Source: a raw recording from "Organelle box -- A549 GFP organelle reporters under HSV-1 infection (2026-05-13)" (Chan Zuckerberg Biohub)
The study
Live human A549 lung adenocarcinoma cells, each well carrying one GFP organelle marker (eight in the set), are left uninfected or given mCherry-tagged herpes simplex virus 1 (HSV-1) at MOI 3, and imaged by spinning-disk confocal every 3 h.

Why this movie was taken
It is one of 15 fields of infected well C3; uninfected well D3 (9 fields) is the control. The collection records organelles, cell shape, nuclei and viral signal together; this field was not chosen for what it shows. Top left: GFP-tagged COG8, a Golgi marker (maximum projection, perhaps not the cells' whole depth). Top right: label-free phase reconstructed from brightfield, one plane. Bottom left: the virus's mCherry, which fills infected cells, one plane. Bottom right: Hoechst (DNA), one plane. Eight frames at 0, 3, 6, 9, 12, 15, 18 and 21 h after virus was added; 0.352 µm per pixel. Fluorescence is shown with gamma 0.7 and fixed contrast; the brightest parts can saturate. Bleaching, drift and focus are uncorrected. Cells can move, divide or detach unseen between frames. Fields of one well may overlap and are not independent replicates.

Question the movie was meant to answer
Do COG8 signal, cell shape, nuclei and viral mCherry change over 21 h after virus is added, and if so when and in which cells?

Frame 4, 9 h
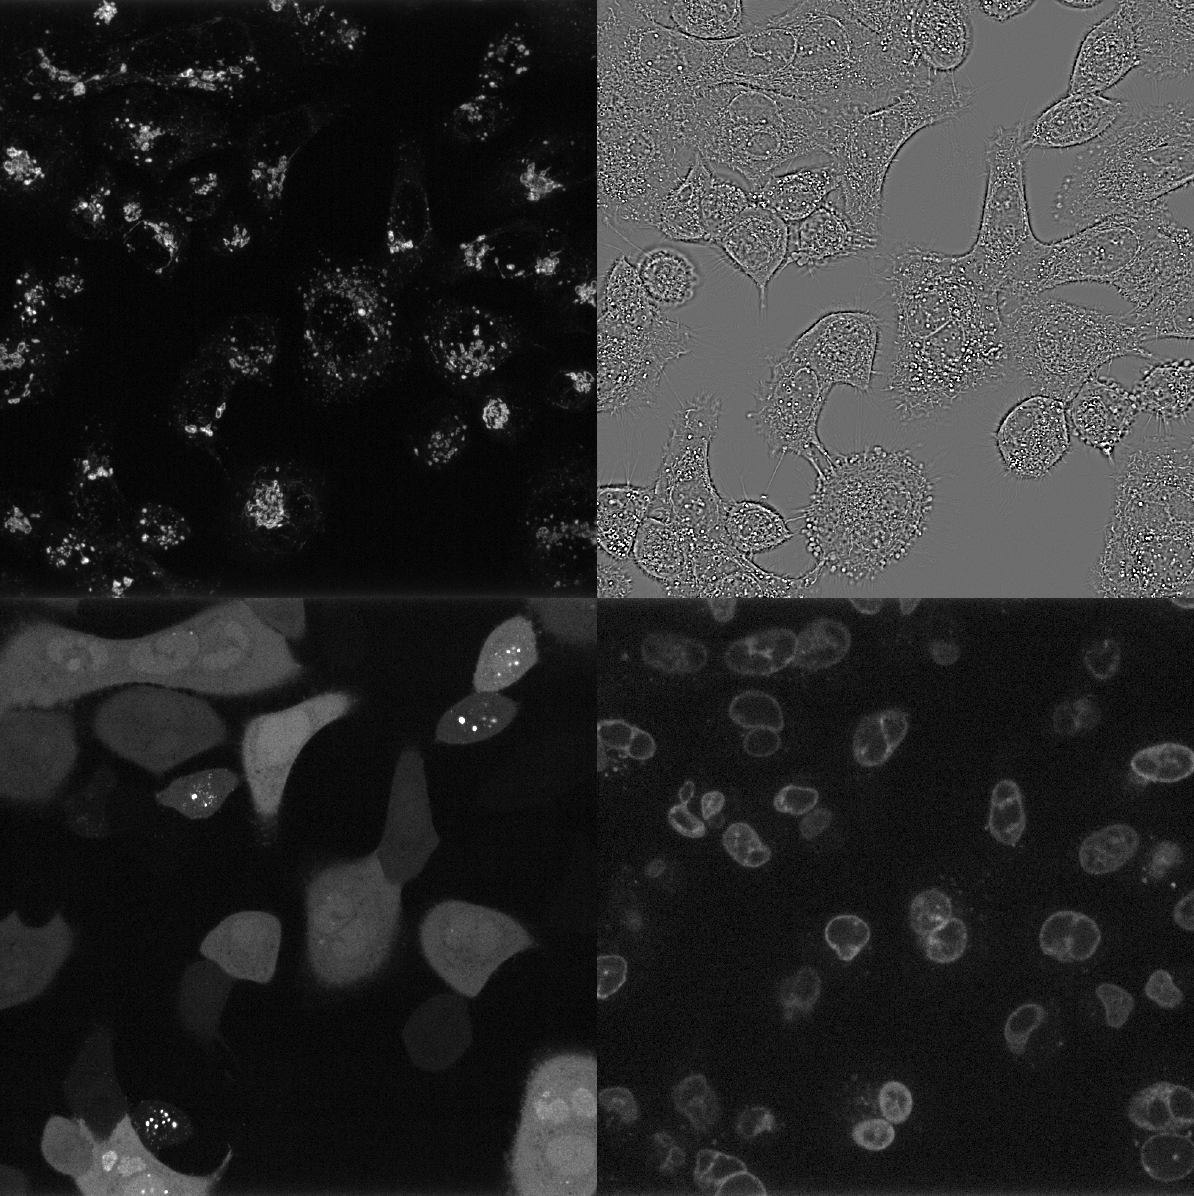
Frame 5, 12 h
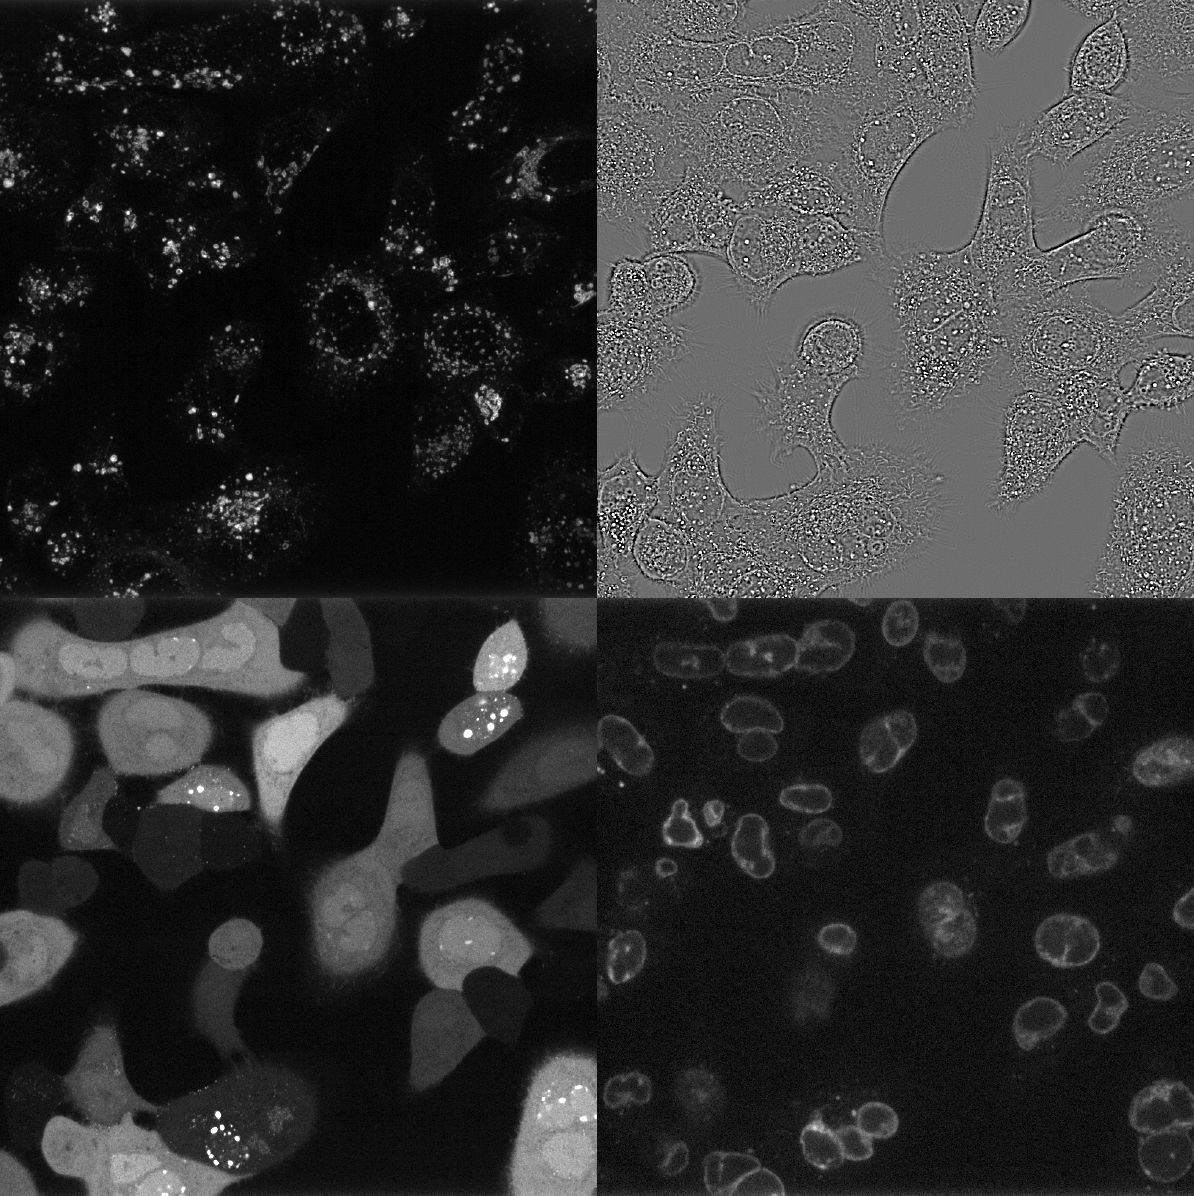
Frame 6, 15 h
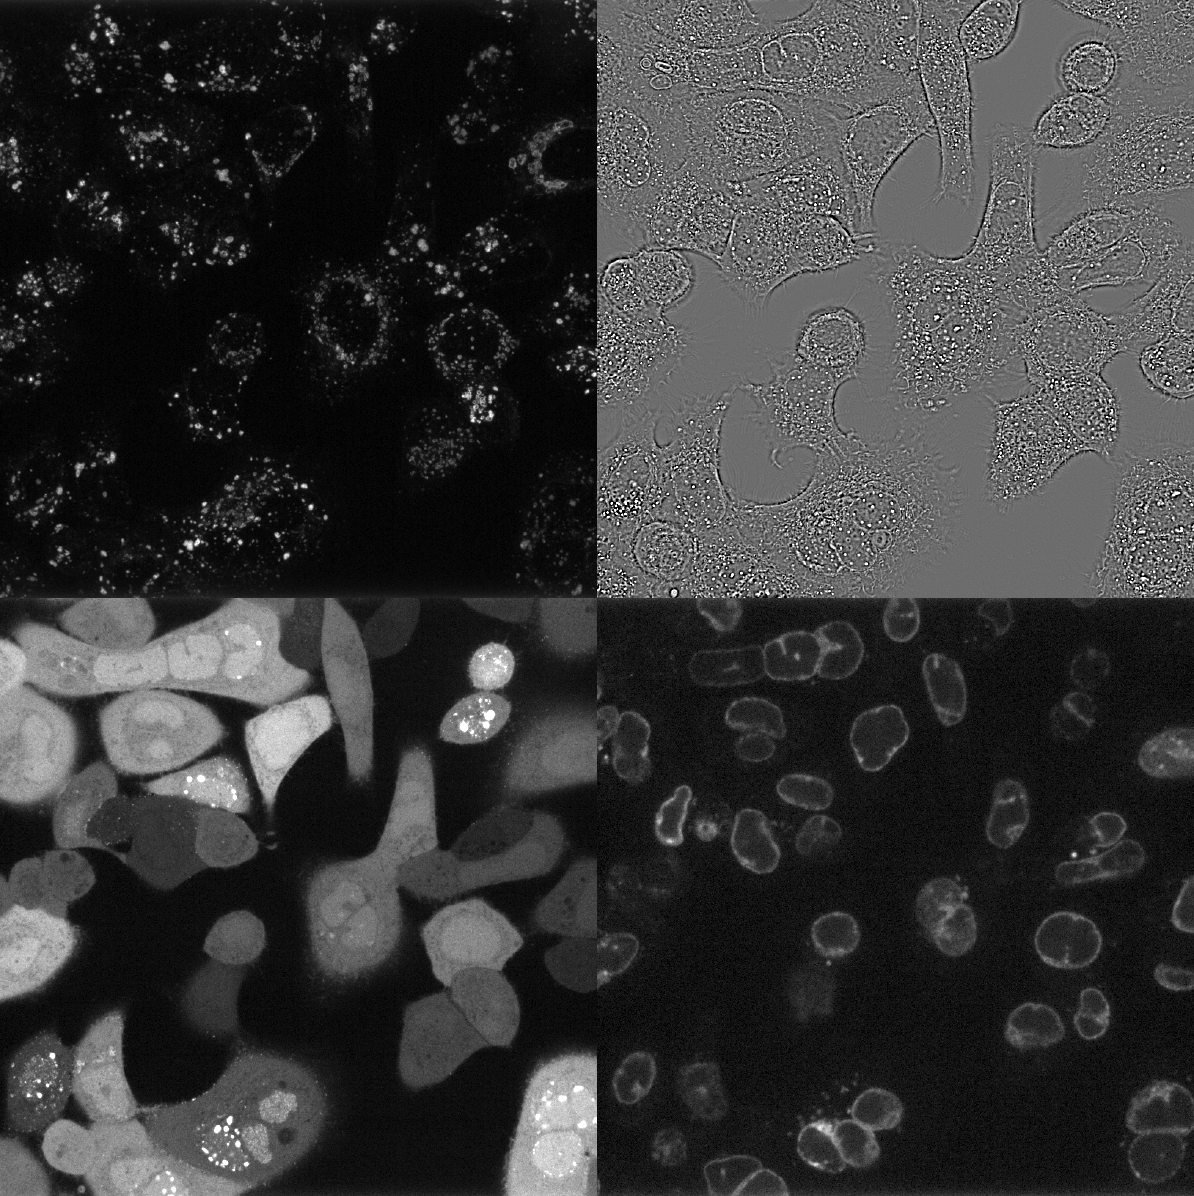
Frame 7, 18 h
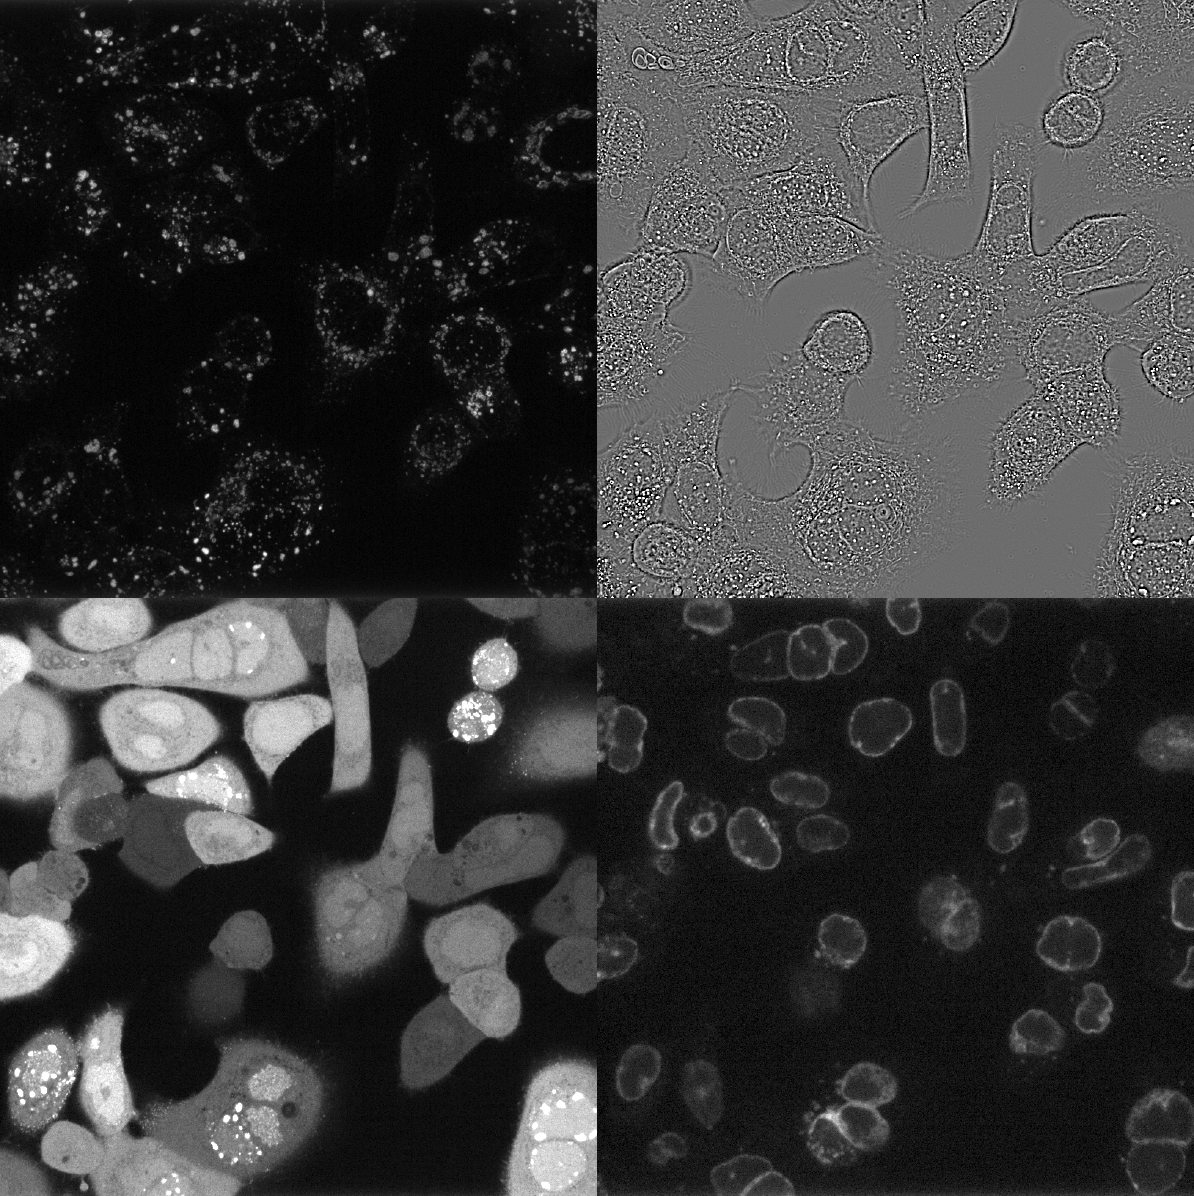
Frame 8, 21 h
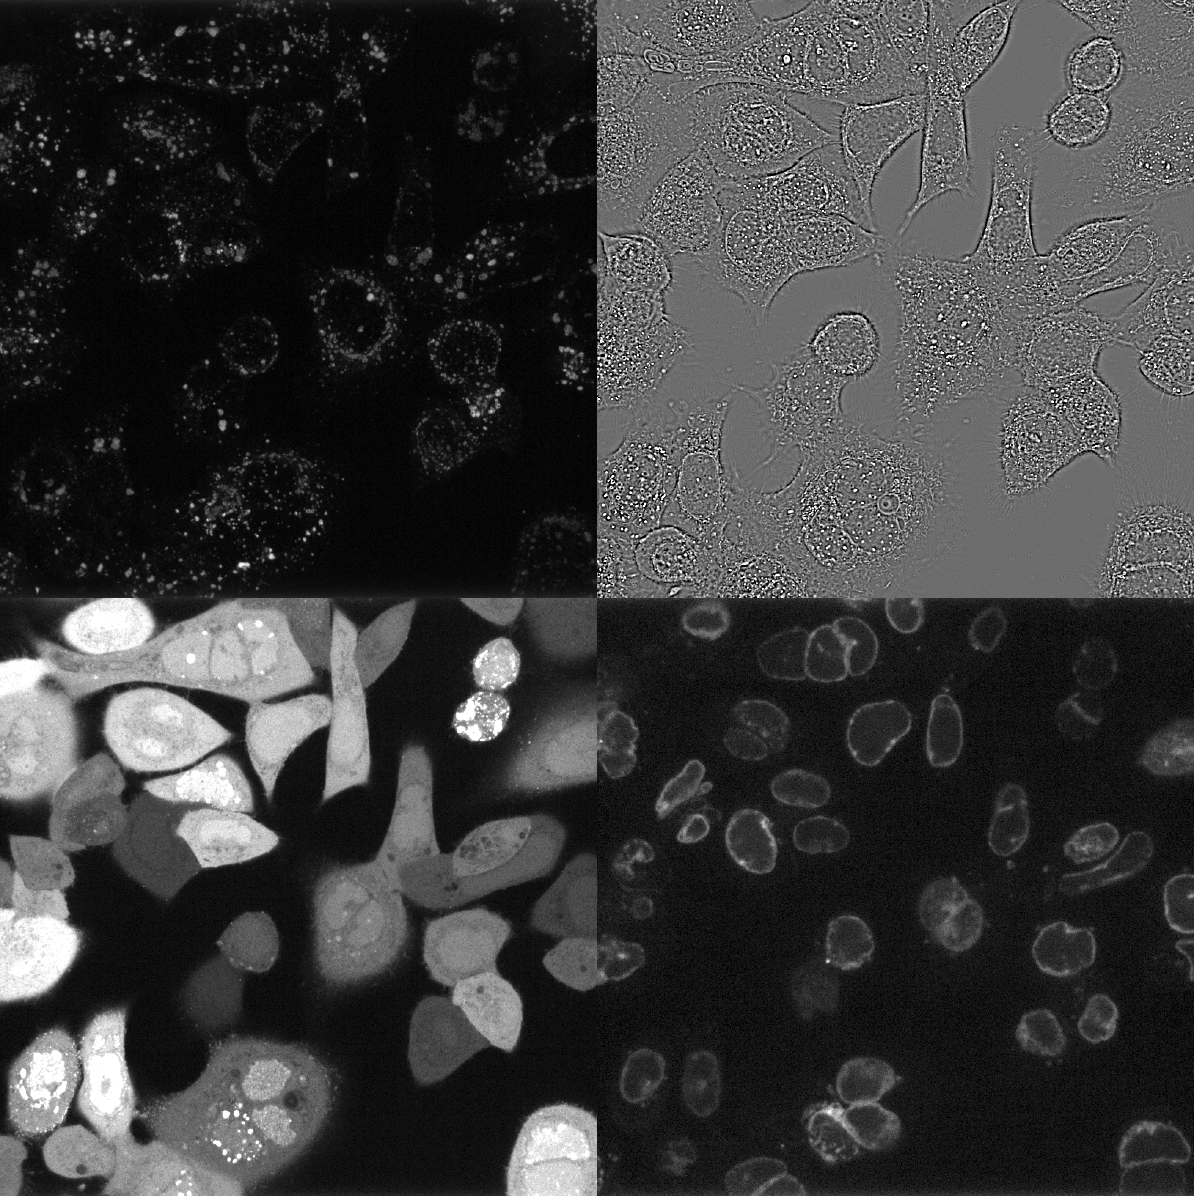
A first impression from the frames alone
Nuclei that apparently share one cytoplasm keep different viral states. Seen: one nucleus carries bright spots from 9 h, before the apparent merger at 12 h. The two nuclei beside it later become granular and mCherry-rich without acquiring the same large spots, and the difference lasts to 21 h. Established: soluble viral proteins should mix in a shared cytoplasm and be imported into each nucleus. Inference: the spotted or smooth state would then be held locally in each nucleus (its genomes or replication compartments) rather than set by the cytoplasm. The recipient nuclei may also be filling with protein made elsewhere, without replicating viral DNA.

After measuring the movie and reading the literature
Nuclei sharing one infected cell often differ
In 10 of 14 herpes-infected cells with several nuclei, neighbouring nuclei inside one apparent cell body looked different at some time, but in only 4 of the 14 did the difference last to the end, so nuclei are often out of step even though most catch up.

Herpes simplex virus replicates in the nucleus but makes its proteins in the cytoplasm, so a cell with several nuclei can show whether infection state belongs to the cell or to each nucleus. The decisive tests, a membrane marker and viral DNA in each nucleus, cannot be run here. What follows is about appearance; the cause is inferred.

The first reader's observation stands. At 9 h a small cell has eight bright nuclear blobs, while a large binucleate cell nearby is at background. At 12 h they share one outline. Cytoplasmic mCherry is smooth from end to end (73/59/59; 198/187/191 at 15 h), with a gentle slope of about 20% in most frames, whereas a touching neighbour stays distinct. The donor nucleus keeps 7-14 blobs to 21 h; the others have at most one, by the donor border. They grow granular domains instead.

'Keep' needs a count. In the 14 clearest multinucleate infected cells of four fields, scored by eye and unblinded, nuclei differed at some time in 10, but to the last frame in only 4, of which 2 are cut by the frame edge. Six became similar and four never clearly differed. Out of step, then usually catching up, describes these cells better than a held state.

The first reader's idea that recipients fill with protein without replicating is disfavoured in this cell: they contain Hoechst-excluding domains as soon as they are positive (correlation -0.71 to -0.82 at 12-15 h with hand outlines; weaker with faulty automatic ones), and their Golgi had already changed by 6-9 h. The blobs may simply be aggregates, as described for fluorescent VP26; the record does not name the tag.

One cell in C3_2 does fit that idea. Two cells look merged by 6 h, with equal cytoplasmic mCherry (71/73, then 285/285 at 9 h) and similar nuclear uptake, but one nucleus has marginated chromatin (rim/core 1.12-1.38) and the other not (0.80-0.94) from 6 to 21 h. A faint mCherry dip between the nuclei later on leaves room for two abutting cells.

I put nucleus-by-nucleus timing set by genome arrival at about 60%. Single planes, 3 h gaps and saturated blobs limit it, and every infected field comes from one well. The uninfected field lacked the signal.

The nearest work opened (PMC6546242) already describes separate compartments within one nucleus. Left as new is following unlike nuclei in one apparent HSV-1 cytoplasm, which ten searches did not turn up. It extends known biology rather than overturning it.

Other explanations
1. Abutting or overlapping cells, no shared cytoplasm. Main cell about 12%, F about 20%. For: one plane, no membrane marker; in F the two cells were separate at 3 h, and a faint mCherry dip separates the nuclei from 12 h (for example 531 to 450 to 586 at 12 h; 738 to 524 to 636 at 21 h). Against: in A no step; in F equal cytoplasm at 6 and 9 h. Later F readings are unequal (270/386 at 12 h, 222/560 at 15 h, 632/556 at 18 h, 623/518 at 21 h); the low 12 and 15 h values are from a point at the cell edge, so they do not test the matter.
2. Blobs are inert aggregates of tagged protein that persist and say nothing about replication state (about 50% as the cause of the spots; compatible with the main explanation). For: known for fluorescent VP26. Against as the whole story: chromatin differs in F, domains in D. The tag is not named.
3. Import without replication: main cell about 15%; F upper nucleus about 60%.
4. Focus or plane: about 10% for the main cell, higher for the two edge-cut cells; spots out of plane could be missed.
5. Mixed virus variants in the stock: about 10%, untestable.
6. Nuclear differences in cell cycle or DNA content, not virus: possible for F (brighter Hoechst at 0-3 h), untested.

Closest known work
Nearest opened: PMC6546242 (passages), a review. Replication compartments arise from separate genomes, differ in size within one nucleus and coalesce; viral proteins from one can spread to the others in that nucleus. Left as new: comparison between nuclei of one cytoplasm over time.
PMC3432071 (passages): tagged VP26 forms nuclear aggregates that are not replication compartments; tag in this movie unknown.
PMC4664988 (passages): aggregation depends on the fluorescent protein and expression level.
PMC5473834 (passages): chromatin margination as the HSV-1 compartment grows; no multinucleate comparison in the passages read.
PMC3033373 (passages): VZV polykaryons with capsid protein in PML cages; no time course of unlike nuclei in the passages read.
PMC8537622 (passages): HSV syncytia often hold up to 10 nuclei; no per-nucleus state in the passages read.
PMC9431706 (passages): abstract says one genome reactivates per quiescent cell; nothing on syncytia in the passages read.
PMC5671993 (not opened; abstract): onset of HSV-1 gene expression differs by more than 3 h between cells; here the difference is between nuclei.

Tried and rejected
Automatic watershed outlines: wrong for touching nuclei in cell A at 12 and 21 h and cell D at 15 and 21 h; their spot counts (for example 7-10 'spots' in recipients of A) conflict with the nearest-nucleus counts and were not used. Donor ellipses were off-centre at 18-21 h. Rim/core in cell A is confounded by a bright band between nuclei. Fixed cytoplasm points in F left the cell at 12-15 h. Simple dilution of donor mCherry as the source of the 12 h signal is unlikely (small donor only slightly above background), by rough inference, not modelled. Donor mCherry-Hoechst positive correlation may be bleed-through; not interpreted. The last literature search was refused.
Could processing produce it? mCherry and Hoechst are single planes, not projections, so projection cannot merge nuclei, but spots above or below are lost. Gamma and fixed contrast saturate the blobs, so blob intensity is not measured. No averaging was applied by me beyond light smoothing. Sampling every 3 h hides the fusions. The GFP panel is a projection, so 'one Golgi' is weak evidence of one cell.

